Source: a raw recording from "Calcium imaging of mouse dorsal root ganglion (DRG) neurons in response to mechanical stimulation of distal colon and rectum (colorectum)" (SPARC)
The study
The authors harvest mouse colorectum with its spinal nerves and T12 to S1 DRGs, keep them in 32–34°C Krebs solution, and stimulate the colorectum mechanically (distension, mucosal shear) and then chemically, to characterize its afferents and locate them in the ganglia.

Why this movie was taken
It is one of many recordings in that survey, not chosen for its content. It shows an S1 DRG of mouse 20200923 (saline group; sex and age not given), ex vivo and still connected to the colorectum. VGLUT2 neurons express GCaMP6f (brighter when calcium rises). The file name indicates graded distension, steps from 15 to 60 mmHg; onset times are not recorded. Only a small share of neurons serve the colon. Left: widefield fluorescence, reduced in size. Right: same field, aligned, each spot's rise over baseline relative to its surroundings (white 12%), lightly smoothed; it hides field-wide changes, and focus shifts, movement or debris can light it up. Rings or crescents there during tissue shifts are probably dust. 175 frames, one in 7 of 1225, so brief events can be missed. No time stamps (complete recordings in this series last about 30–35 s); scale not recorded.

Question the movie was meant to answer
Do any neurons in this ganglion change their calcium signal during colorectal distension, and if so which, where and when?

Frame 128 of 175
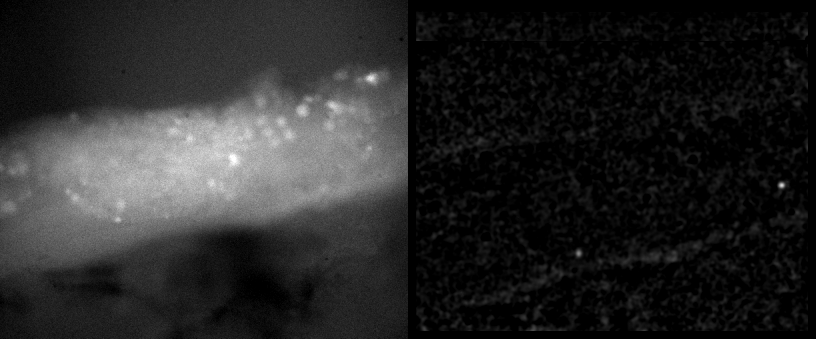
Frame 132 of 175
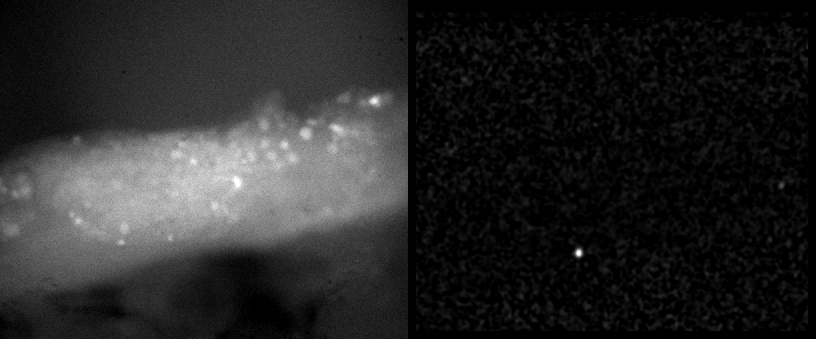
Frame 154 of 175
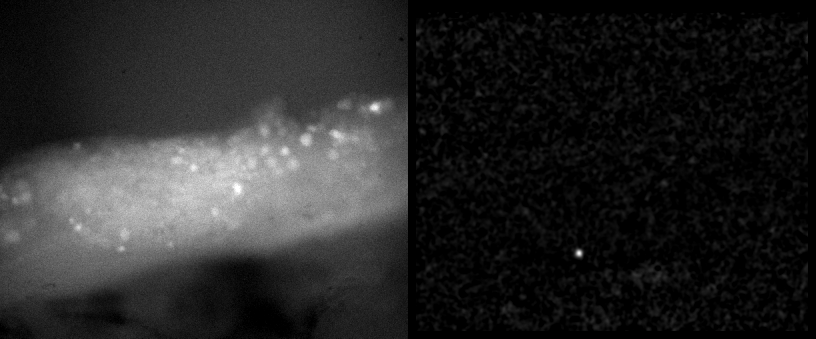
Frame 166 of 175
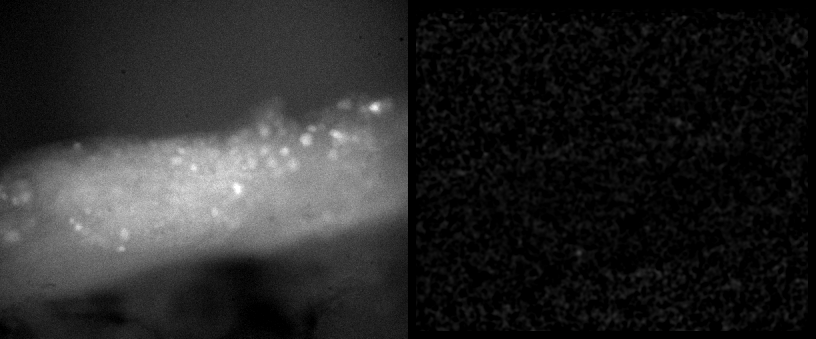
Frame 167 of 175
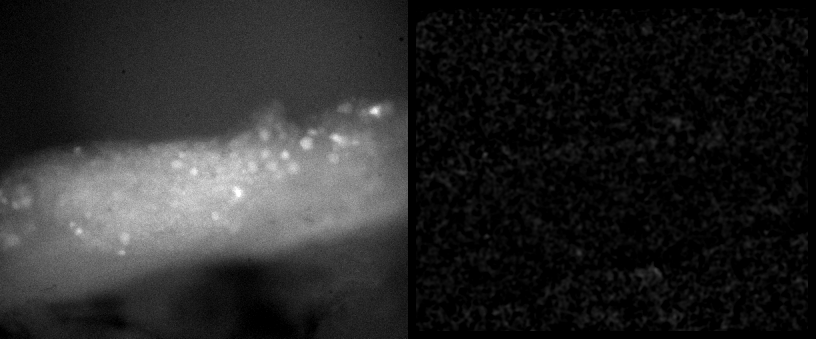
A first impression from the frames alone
A neuron fires once, starting at the very end of the largest displacement and peaking about 2 s after the tissue returns. Seen: the soma is absent at frame 124 and faint at 128, before the main return (129-130). It keeps brightening while the ganglion drifts slowly back, peaks near 139-143 and fades once the tissue is still. Larger somata nearby stay steady and the decay occurs without movement, so focus explains it poorly. Known: an ordinary distension afferent fires during loading and falls at release. Inference: the cell may sense slow wall recoil or a rebound contraction, or give a delayed after-discharge to the strongest stretch. Onset before the return argues against a pure release ('off') response. The earlier summary reports the same timing in a second recording of this ganglion, which makes chance less likely.

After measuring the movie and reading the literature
A gut-linked ganglion's neuron fires after strongest stretch
In a mouse ganglion still wired to the gut, one small nerve cell stayed quiet through three gut stretches and nearly all of the strongest one, then lit up for several seconds around its end, in both of the two recordings of that ganglion, though it began just before the release in one and just after it in the other.

Most colorectal afferents are described by how they answer distension or flow while it is present. One small neuron in this S1 ganglion behaves otherwise, and the evidence is one cell in one mouse, in two recordings.

What could not be tested comes first: no pressure, gut diameter, muscle block, tracing, full-rate frames or unstimulated recording of this ganglion exists here. One test also went against the first reader: the exact onset does not repeat.

The ganglion's displacement supplies the stimulus clock, four steps of growing size of about 25 frames each; with the paper's 5-s steps a frame is about 0.2 s. The cell is flat through three steps, three short gaps and the first 22 frames of the fourth step. It passes four standard deviations at frame 128, before the tissue returns at 129-131, climbs to 35% at 142 and fades while the tissue is still. Raw frames without interpolation show the same, and random tissue spots do not (1 of 400, overlapping the cell itself). Focus and processing are poor explanations.

The paper describes simultaneous two-plane imaging, so Lyr1 could have been the same event seen twice. It very probably is not: dust lies on the same pixels while the tissue is shifted, event lags are unequal, and one strong Lyr1 responder is silent in Lyr2. In Lyr1 the same cell again stays silent through all loadings and peaks at 142-144. But it starts at frame 134, after a return at 131-133, some 0.6-0.8 s later in phase than in the main movie. The argument that an early onset excludes a release response therefore rests on 1 of 2 recordings.

Two readings remain level: delayed recruitment by the strongest stretch that outlasts it, or a response to wall recoil or rebound contraction. Contraction-activated muscular afferents are established, though they also answer stretch, and the 2021 bath recipe lists no nifedipine, unlike that of 2019. Coincidence keeps real weight (about 25%): two other Lyr1 cells began firing about 4 s after the release without repeating in Lyr2, and this cell was picked after the fact. Flow-driven or pure release responses are less likely, because three earlier releases were silent, though those gaps were short.

The source text describes no such cell; its figures could not be seen. Nine searches of the open library found no case. What is left as new is a timing pattern in one neuron: real, seen twice, cause unknown.

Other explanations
1. Focus, motion or processing artefact (about 3%). For: a large tissue jump nearby. Against: raw frames without interpolation show it, neighbours steady, compact footprint, decay in still tissue, random spots negative, same cell in Lyr1.
2. Lyr1 and Lyr2 are one event seen by two cameras, so no replication (about 5%). For: the paper describes simultaneous two-plane imaging; both peaks fall near frame 142. Against: dust on identical pixels (background correlation 0.65, best at offset 0,0) while tissue is shifted about 21 and 12 px; step lags +2 to +3 but last small jump at 160 versus 166; Lyr1 responder at 232,249 (26%) flat in Lyr2; target onset differs by about 6 frames.
3. Spontaneous or non-gut activity that fell there twice (about 25%). For: onset phase not identical; Lyr1 cells 170,234 and 193,238 start at about 152-155 in rest and do not repeat in Lyr2; no no-stimulus control. Against: peak phase repeats in the same cell.
4. Pure release (off) response (about 4%). For: Lyr1 onset at or after return. Against: main onset 1-2 frames before the return at 7-9 SD; nothing after the first three releases.
5. Mucosal afferent driven by outflow (about 6%). For: the paper's mucosal class ignores distension and answers flow. Against: main onset precedes the return; earlier emptyings silent. No shear recording of this ganglion.
6. Ordinary high-threshold distension afferent. Against: nothing in the first 22 frames (about 4.5 s) at the top step in main and none in the whole hold in Lyr1.

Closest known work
Nearest opened: PMC6288476 (review, opened by passages). Same: muscular colorectal afferents are activated by contraction of circular or longitudinal muscle. Differs: they also respond to stretch; this cell showed no response to three steps or to the loading of the fourth. Left as new: only the timing pattern in one cell.
PMC7991386 (opened): same laboratory, preparation and stimulus; no cell active only around the end of the strongest step is described.
PMC6513768 (opened in part): 791 lumbosacral afferents, 8.3% in S1, same four classes, nifedipine and indomethacin in the bath; no release or after-discharge class in the passages read.
PMC3791392 (opened by passages): mouse rectal endings fire throughout maintained stretch, with muscle paralysed. Differs: firing is during the hold.
Nine searches showed no title or opening describing colorectal afferents active only after distension. Classical single-fibre work is largely outside this library, and I did not open the other hits.

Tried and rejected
Consistent pre-return onset: tested with four ROI sizes and noise resampling; holds in 1 of 2 recordings.
Artefact of averaging, alignment or sampling: the right panel is smoothed and excerpted, but the result stands on the left panel sampled without interpolation. Lyr1 as deposited has moving black borders that follow the tissue steps, so it was already stabilised. Keeping one frame in 7 cannot create a 30-frame transient, but it limits onset to about 0.2 s and could hide brief single-spike responses in earlier steps.
Lyr1 as a second simultaneous camera: rejected.
Focus explanation: rejected.
A match in 0910 T12: 1-2% with 0.7% noise and alignment jumps; not counted.
Automatic detection in two low-contrast movies (0625 L1 and 0206 T13 shear) gave 100 or more mostly noise peaks, so no spontaneous rate could be estimated.

